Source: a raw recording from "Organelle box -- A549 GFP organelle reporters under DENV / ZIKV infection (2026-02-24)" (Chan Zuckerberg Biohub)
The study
Live human lung adenocarcinoma cells (A549), each well carrying one GFP-tagged organelle marker, were imaged in 3D every 6 h on a spinning-disk confocal, either uninfected (two wells) or infected with dengue or Zika virus. The collection allows organelle and cell appearance to be compared across these conditions.

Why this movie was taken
It is one field of uninfected control well A3, one of 17 uninfected fields with this marker; fields of one well may overlap. Left: GFP-tagged VPS35, a marker for retromer/endosomes, as a maximum projection that may not span the cells' whole depth. Right: label-free phase, reconstructed from brightfield, one plane of the same field. No virus was added here, and no channel reports infection. There are only 4 frames, at 0, 6, 12 and 18 h after the first frame; 0.352 µm per pixel. Cells can move, divide or detach unseen between frames. Fluorescence is reduced in size, with gamma 0.7 and fixed contrast; the brightest parts can saturate. Bleaching, drift and focus are not corrected. The field was not chosen for what it shows and may be uneventful.

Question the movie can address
In uninfected cells, how do the VPS35-GFP signal and the cells' number, shape and arrangement compare across the four time points?

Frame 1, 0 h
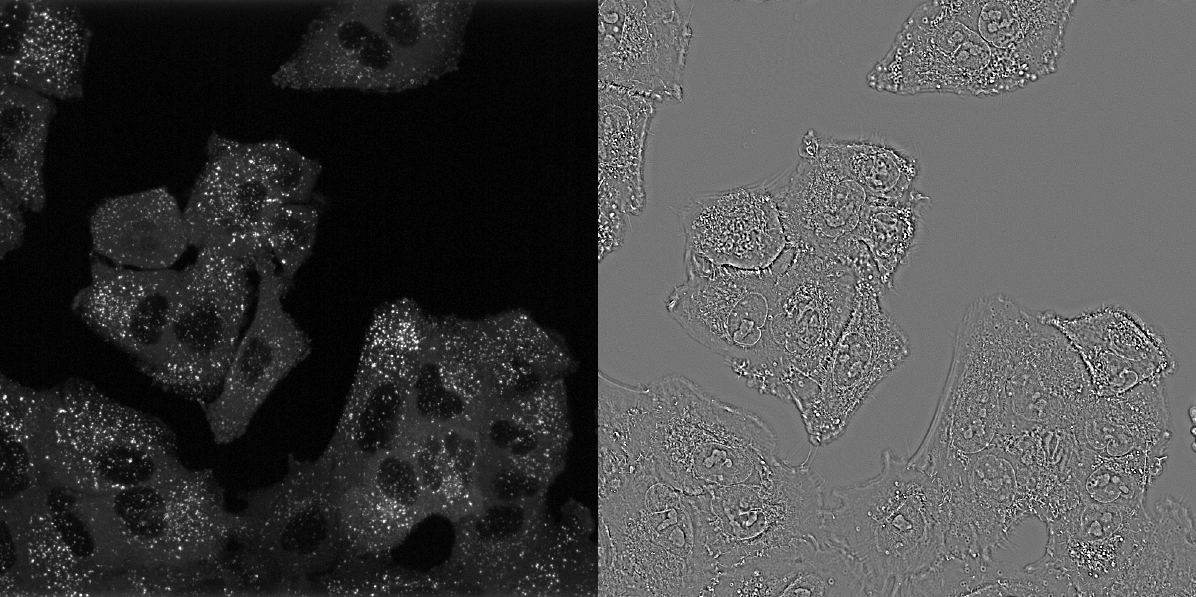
These A549 cells, a lung epithelial line, sort membrane proteins through endosomes, and VPS35-GFP marks where that happens. VPS35 is the core subunit of retromer, which is recruited from the cytosol onto endosomes, where it helps send receptors and transporters back to the Golgi or plasma membrane rather than on to lysosomes. The tagged protein should therefore occupy two pools, and both are visible: bright puncta, most likely retromer-bearing endosomes, over a dim cytosolic haze, with nuclei left as dark ovals.

With no virus added, the next 18 h will show how much this pattern and the cells themselves vary on their own. Six-hour gaps far exceed the seconds-to-minutes movements of endosomes, so only the population of puncta can be compared, not individual carriers.

The cells now form adherent islands with open substrate between them, leaving room to spread and divide. Most are flat, with clear nuclei and nucleoli in phase. Puncta are scattered through the cytoplasm but unevenly: they crowd toward one tip of the lower-right island, while one compact, granular cell in the central island has finer, fainter puncta and a poorly outlined nucleus. That cell may be thicker, or perhaps preparing to divide; one frame cannot tell. No cell is clearly in mitosis or dying.

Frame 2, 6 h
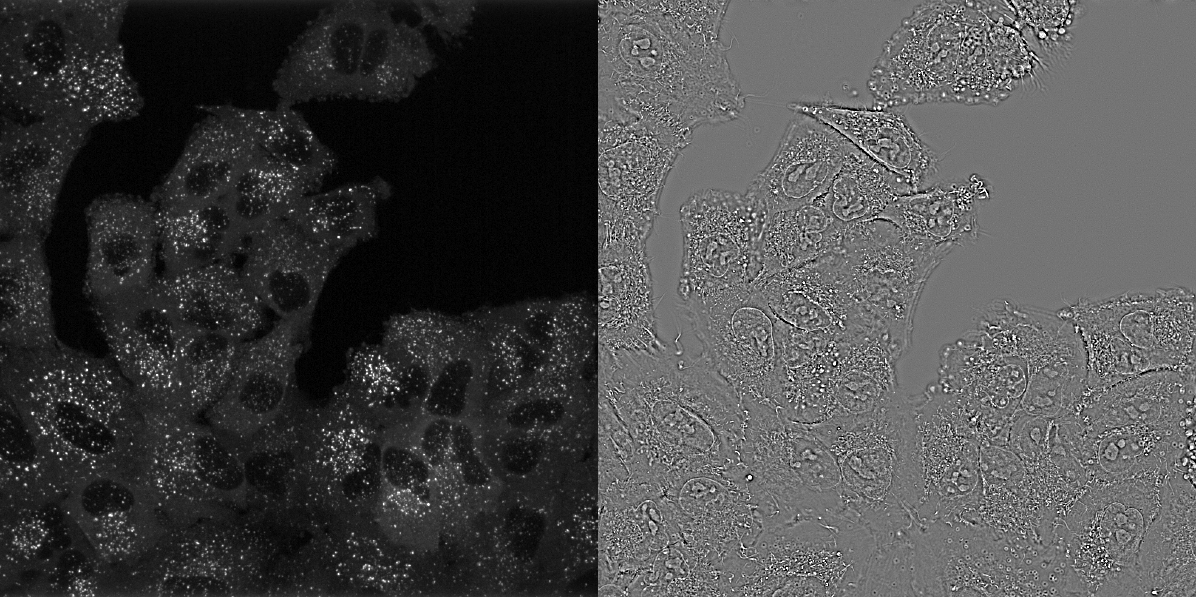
The epithelial islands are spreading and joining into a more continuous sheet, and covered substrate rises from about 58% to 73%. The central island now meets the cells below it and also reaches the island at the top, so every group is already linked, some only by narrow contacts. The notch between the two lower groups, which were touching at their base, has mostly filled. The uppermost left-edge cell has advanced about 20 µm inward while the top island's free right flank has drawn back slightly, opposite movements that stage drift cannot explain. Probably actin-driven protrusion carries the margins forward until cells make contact. The central island also shows more nuclei, roughly ten against seven. Division is likely to contribute, but migration could too, and no mitosis was caught.

A cell where the compact one sat, probably the same cell, is flatter, with a clear nucleus and still fine, dim puncta. This favours thickness as the reason its nucleus was obscured, although an unseen division remains possible. Since the puncta stay dim after flattening, compactness alone does not explain them.

VPS35 remains in puncta over cytosolic haze, at much the same density per covered area as before, so retromer still looks endosome-associated. Several central cells now gather puncta beside the nucleus, perhaps through dynein-driven transport, while others keep them dispersed.

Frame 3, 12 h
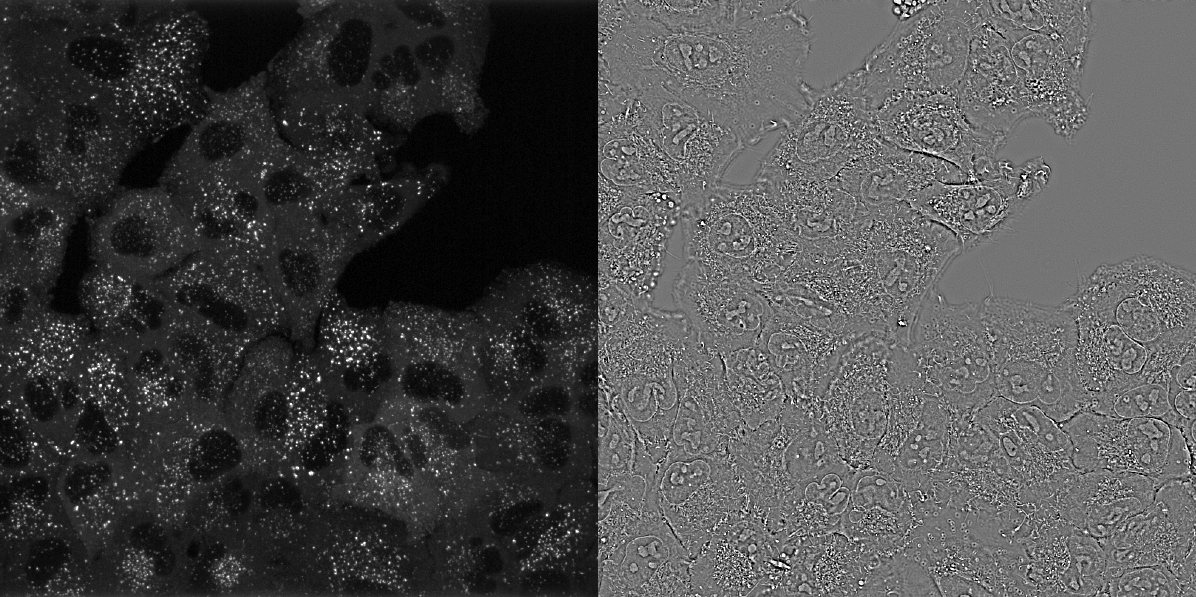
The already touching islands are broadening their contacts into one nearly continuous epithelial sheet, now covering about 85% of the field. The top island abuts the central one along a wider front, and left-edge cells have advanced until only two narrow clefts, each about 230 µm², remain between them and the central island. A gap also persists beside the top island, and the notch toward the lower-right group has partly closed. The large open area at right remains, although some cells along it have extended and one carries a ruffled tip, so spreading probably continues there.

Division is probably contributing too. At the base of the sheet, where one broad cell lay at 6 h, two neighbours now hold tight VPS35 clusters in mirror image, about 32 µm apart, with their nuclei facing each other and a dense bar about 7 µm long between them in phase. This looks like a sister pair still joined by a midbody bridge, though neither chromosomes nor microtubules are labelled. Nuclei are more numerous in the lower sheet, and inward migration may add to this.

Retromer still divides between puncta and cytosolic haze. The perinuclear clusters in the central cells have loosened, while others lie beside nuclei elsewhere, so clustering looks cell-specific rather than sheet-wide. The lower-right group's tip stays rich in puncta, and what is probably the same left-flank cell keeps fine, dim ones, perhaps reflecting differences in expression or endosome content.

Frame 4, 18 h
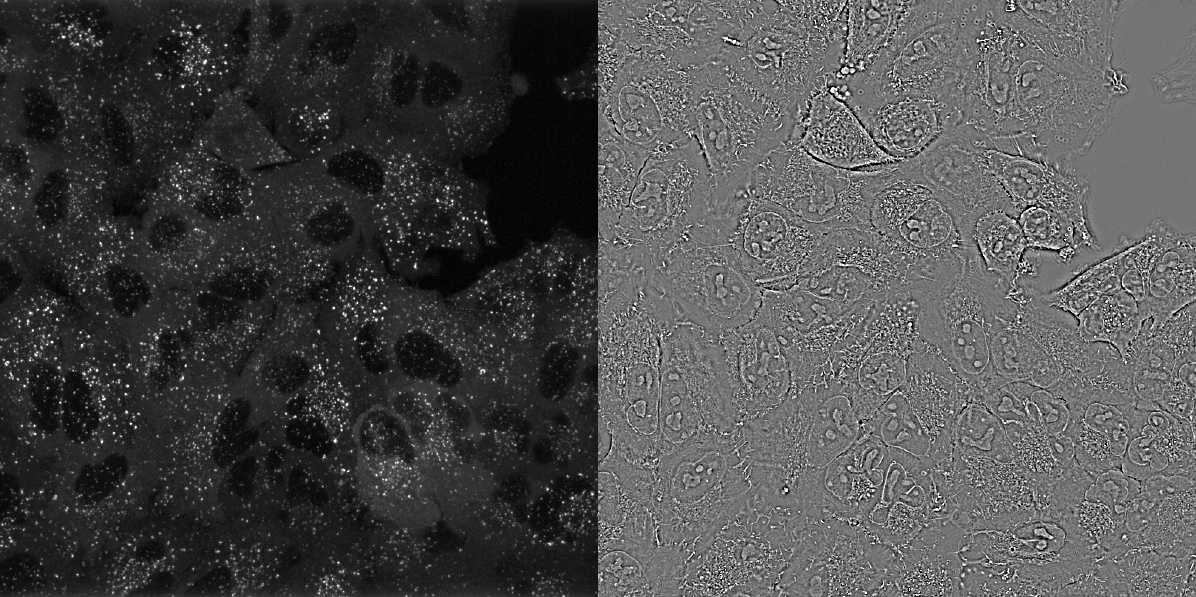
The epithelial cells have closed most of the remaining gaps and now form a nearly confluent sheet, about 94% of the field. The left clefts and the gap beside the top island are gone, the central cells have met the lower-right group across most of the notch, and only a pocket of bare substrate remains at upper right, with another cell edge entering from its far side. Spreading and migration probably did most of this.

Division probably added cells. The large upper-left cell, with one nucleus and bright puncta massed toward its margin at 12 h, appears to have been replaced by two cells, each with a bright VPS35 cluster beside its nucleus. A straight, dense bar about 7 µm long lies between them in phase, as a midbody bridge would. If so, both sisters inherited a share of the retromer-bearing endosomes. Two small, rounded cells at the pocket's edge could also be recent daughters, but with weaker evidence. Near the top, a compact, granular, sharp-edged cell may be thickened or squeezed by its neighbours.

Retromer keeps its two pools. The bright-puncta cell at the former island tip and a lower cell with strong haze and a juxtanuclear cluster still look distinctive, suggesting cell-specific differences that outlast individual carriers. The left-flank cell can no longer be followed confidently. Over 18 h, uninfected cells changed mainly in coverage and crowding, while puncta density stayed near 70 per 1000 µm², without a sheet-wide shift.

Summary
Retromer, with VPS35 as its core subunit, is recruited from the cytosol onto endosomes, in part by Rab7 and SNX3 (PMC5105194), where it helps retrieve receptors and transporters from degradation. At all four time points, VPS35-GFP fits this two-pool system: bright puncta, probably retromer-bearing endosomes, over a cytosolic haze that leaves nuclei dark. Individual endosomes move far faster than the 6 h sampling, so the persistent punctate pattern reflects a maintained population, not static carriers.

The epithelial cells changed much more. At 0 h they formed separate islands with wide substrate between them. By 6 h the central island had met both the cells below it and the top island, linking all groups. By 12 h these contacts had broadened, leaving narrow clefts on the left and open substrate at right, and by 18 h the sheet was nearly confluent except for a pocket at upper right. Spreading and migration probably drove closure. Division likely added cells: two probable sister pairs, one at 12 h and one at 18 h, lay on either side of a midbody-like bar, although no mitotic spindle or chromosome plate was caught. Puncta distribution varied between cells, from dispersed to clustered beside the nucleus.

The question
The movie answers this partly. Cell arrangement is clear: coverage was about 58, 73, 85 and 94% of the field at 0, 6, 12 and 18 h. Nuclei became more numerous, but the shares due to division and immigration cannot be separated. Most cells stayed flat; compact cells stood out at 0 and 18 h. VPS35 kept its punctate and diffuse pools without a sheet-wide redistribution: detectable puncta stayed at roughly 65–73 per 1000 µm² of covered area, and their median brightness and the haze each varied by less than about 10%. Per-cell values were not measured, and focus and projection depth still limit intensity comparisons. Another field of this well was similarly steady, whereas one in the second uninfected well fell from about 61 to 47 puncta per 1000 µm², so one field cannot define the range of uninfected behaviour.

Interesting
1. Retromer-bearing endosomes may be shared between sisters as mirror-image clusters. In both probable pairs each cell holds a compact VPS35 cluster beside its nucleus, away from the bar between them. Recycling endosomes are known to accumulate in the intercellular bridge (PMC4284674), so these retromer clusters may be a separate population. Moderate confidence in division, low in partitioning: two pairs, seen once each. Imaging every few minutes with DNA and tubulin labels would test it.

2. Compact, granular cells at 0 h (central island) and 18 h (near the top) have fine, dim puncta, and similar cells occur in another uninfected well. The 0 h cell did not have fewer puncta than the field average, and what is probably the same cell kept dim puncta after flattening. Retromer leaving endosomes as cells round is therefore not supported; low expression, smaller endosomes or puncta outside the projected depth remain possible. Full-depth stacks with a membrane label would distinguish these.

3. Puncta crowd toward free margins in particular cells: the lower-right island's tip at 0 h and the upper-left cell from 0 to 12 h. This is not a rule of the sheet: puncta were sparse within 5 µm of free edges and only modestly denser from 5 to 20 µm than farther in, where nuclei take up space. The tip cell also stayed puncta-rich as neighbours closed in. Cell identity may matter more than migration; tracking edge motion and puncta polarity would test it.

4. The top cells contain closely paired nuclei at 6 and 18 h and several small nucleus-like dark areas at 12 h. Some may be binucleate or have irregular nuclei; overlapping cells or vacuoles could also explain this. Low to moderate confidence. DNA and membrane staining in 3D would decide.

